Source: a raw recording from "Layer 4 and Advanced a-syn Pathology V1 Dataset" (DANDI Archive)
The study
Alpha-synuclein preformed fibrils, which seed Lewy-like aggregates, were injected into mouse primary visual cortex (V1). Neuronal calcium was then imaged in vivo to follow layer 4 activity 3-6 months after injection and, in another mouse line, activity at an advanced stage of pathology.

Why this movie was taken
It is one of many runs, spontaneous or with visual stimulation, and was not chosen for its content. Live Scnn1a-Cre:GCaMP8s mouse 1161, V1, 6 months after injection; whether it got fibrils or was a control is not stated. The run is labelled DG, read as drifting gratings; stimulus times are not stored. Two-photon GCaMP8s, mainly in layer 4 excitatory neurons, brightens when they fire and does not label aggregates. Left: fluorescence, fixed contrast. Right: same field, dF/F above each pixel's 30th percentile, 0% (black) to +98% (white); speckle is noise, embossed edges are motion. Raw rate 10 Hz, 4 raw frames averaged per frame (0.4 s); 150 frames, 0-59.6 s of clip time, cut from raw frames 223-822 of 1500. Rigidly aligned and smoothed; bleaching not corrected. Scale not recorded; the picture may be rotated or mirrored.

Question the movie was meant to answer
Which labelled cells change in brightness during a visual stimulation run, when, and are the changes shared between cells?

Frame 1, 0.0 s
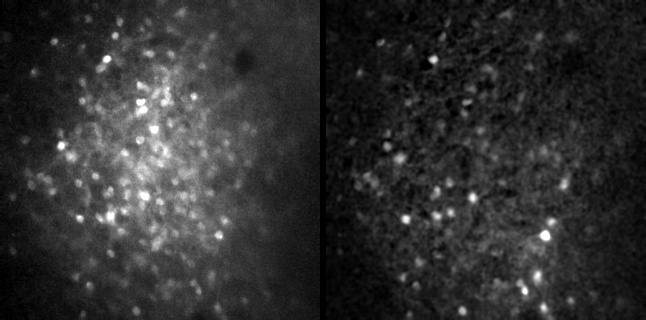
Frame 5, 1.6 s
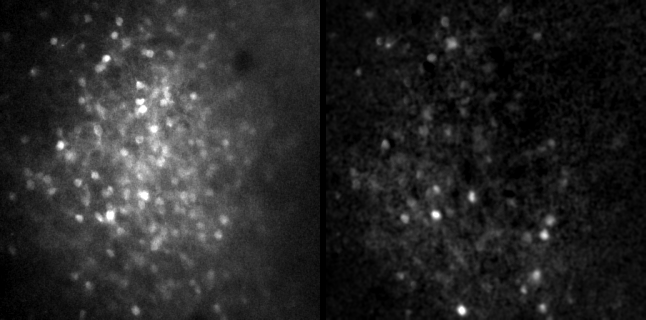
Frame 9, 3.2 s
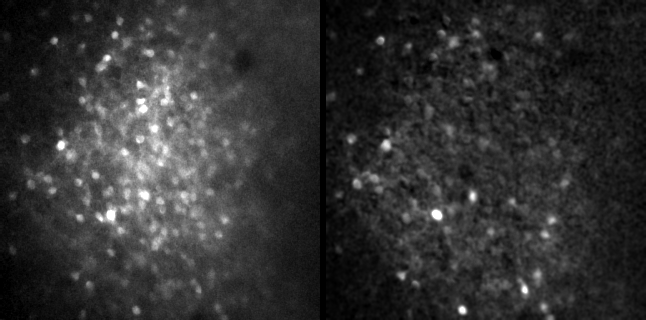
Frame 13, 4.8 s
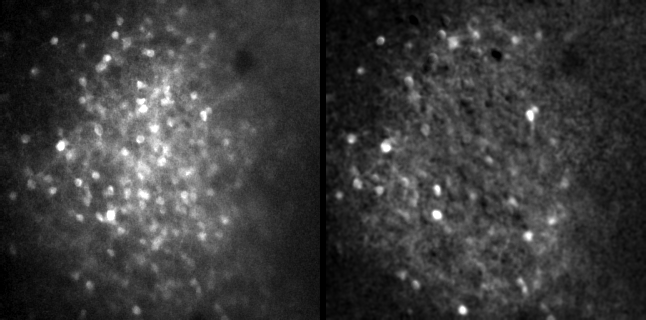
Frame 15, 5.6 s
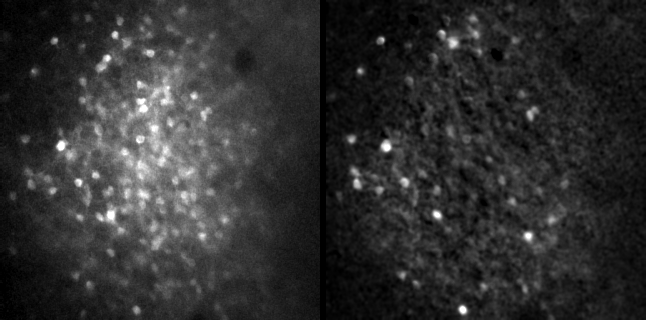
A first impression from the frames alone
Several neurons may return at a shared lag of about 25 to 28 s, suggesting a repeating input sequence. Matching cell positions across the sheets links bouts that the notes treat as separate. The lower-border neuron fires at 8.4 and 33.6 s, the isolated upper-flank neuron at 26.0 and 53.6 s, and the isolated lower-flank neuron at 12.0 to 13.6 and 39.6 s. The central ring-shaped cell is faint at 5.6 s and clear at 32.8 s. A lower-cluster group is active at 0 to 3.2 and 26.4 to 32 s, and a central pair at 22 to 23.6 and 49 to 52 s. A repeated stimulus block would re-recruit different cells at one common lag, which chance recurrence would not favour. This is a guess made after the fact on selected frames. Counterexamples exist: the lower-border cell's long bout at 20 to 25 s has no return near 46 to 51 s, and the bottom-edge cell's early strong bout has no strong return near 28 to 32 s.

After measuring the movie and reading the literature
No secure 26-second replay in V1 neurons
In one 60-second clip, 12 of 92 active neurons start a firing bout about 26 seconds after an earlier one, more than chance by one way of counting but not by others, and none of the five other clips shows it significantly, so a repeating input is not established.

A repeating input is not established. Two tests it needs could not be run: stimulus locking (no times stored) and the full 150 s run. The test that could be run on other recordings went against it: 0 of 5 other movies show a significant excess near 26 s, though the same mouse's other grating run has little power.

The firing itself is real, in part. The lower-border cell fires near 8, 20 and 33.6 s, so one 26 s interval exists, but its largest bout does not return. The upper cell returns weakly, the lower-flank cell's main event is outside the quoted pair, and the ring cell is not above threshold at 5.6 s. Only 2 of 7 lower-group cells are strong both at 0 s and from 26 s, and their first bout began before the clip.

Population measures mostly find nothing. Rapid rises give 30 same-cell pairs against 28 expected; similarity between active sets is at chance; bout peaks give 6 against 5.6. A replay planted in 20% of cells would be seen, but 5-10% might not.

One measure disagrees and should not be hidden. Starts of sustained bouts give 14 pairs, in 12 of 92 cells, against 6.6 expected, or 5.6 when bouts are exchanged between cells so that shared timing is kept (z=4.2). This remains after removing bouts near the tissue motion at 25.6-26 s and those at clip start (9 against 4.3, p=0.010). It weakens with thresholds (lag-corrected p from below 0.002 to 0.67). Excluding 16 cells at or near those cited, the reader's lag still gives 8 against 3.9 (p=0.024), but only 3 of 6 rules reach 0.05. These cells are not independent evidence, because the reader viewed the whole clip. Five of the 14 pairs join one moment, 5-8 s, to another, 32-34 s.

Averaging cannot create such a lag, but the 60 s excerpt holds barely two cycles, truncates early bouts and makes coincidences easy to find.

I favour chance plus selection (about 62%), with a repeat in a small subset (17%) or state changes (17%) open. Seen: the bouts and a method-dependent excess in this one clip. Untested: its cause, and any effect of fibrils, whose presence in this mouse is unknown.

The record reports no such analysis. Nearest is PMC8397750, sparse episodes at fixed times in a repeated movie in V1; a confirmed lag would probably be ordinary stimulus repetition.

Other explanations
(1) Repeated input driving a small subset at about 26 s: about 17%. For: excess of bout starts in 12 of 92 scattered cells, best lag window 24.8-28 s under most rules, not removed by dropping motion or onset bouts. Against: no population or fast-onset peak, bout peaks at chance, absent in three other DG clips (one with low and one with variable power). Stimulus locking untested.
(2) Slow behavioural-state change or movement re-engaging cells: about 17%. For: motion at 25.6-26.0 s coincides with some rises; the same mouse's spontaneous run has a non-significant hump at 25.6 s. Against: the bout swap preserves shared population timing and the excess survives; five cells stepping at 26.0 s is only the 81st percentile. Behaviour was not recorded.
(3) Motion, focus, averaging or excerpting artefact: about 4%. The 0.4 s averaging and rigid alignment cannot create a 26 s lag, but blurred frames 65-66 can fake onsets at 26 s, a single plane hides depth shifts, bright cells are clipped, and the 60 s excerpt leaves early bouts censored and gives barely two cycles. Dropping bouts near the motion leaves 9 vs 4.0.

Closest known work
Nearest opened: PMC8397750 (passages): mouse V1 layer 2/3 cells fire sparse episodes at fixed times in a repeated natural movie with variable gain. Same: recurrence of sparse bouts in V1. Differs: layer, stimulus, known trial timing. Left as new if true: only a 26 s lag in layer 4 in this preparation, which is not established.
PMC3689151 (passages): repeated sequences in hippocampal CA3 ex vivo tested by exchanging events between cells, the null I used; millisecond scale, spontaneous.
PMC7092962 (passages): layer 4 V1 cells mostly respond robustly to drifting gratings; does not test a shared lag.
PMC10684504 (passages): V1 layer 2/3 gratings, 3 s grey and 3 s stimulus; a different study.
PMC8643497 (passages): fibril-seeded mice, S1 layer 2/3 hyperreactivity; no fixed-lag recurrence in the passages read.

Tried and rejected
Circularly shifting each cell's trace, as the first reader proposed, was rejected as a null: a cell's own recurrence is nearly unchanged by it, and mean population similarity is close to a sum of those (argument). A stimulus rhythm was sought: none clear in the main movie within the 0.05-0.5 Hz range tested (global p=0.097); a faster peak near 0.53 Hz, outside that range, was not pursued. The 14.8 s onset excess in 16238956 (global p=0.005) was not seen in the threshold-free test, which is insensitive; not claimed. In 16238956 the bout swap also gave an excess at 20.8 s (global p=0.018): apparent lag peaks of this kind arise at other lags too.

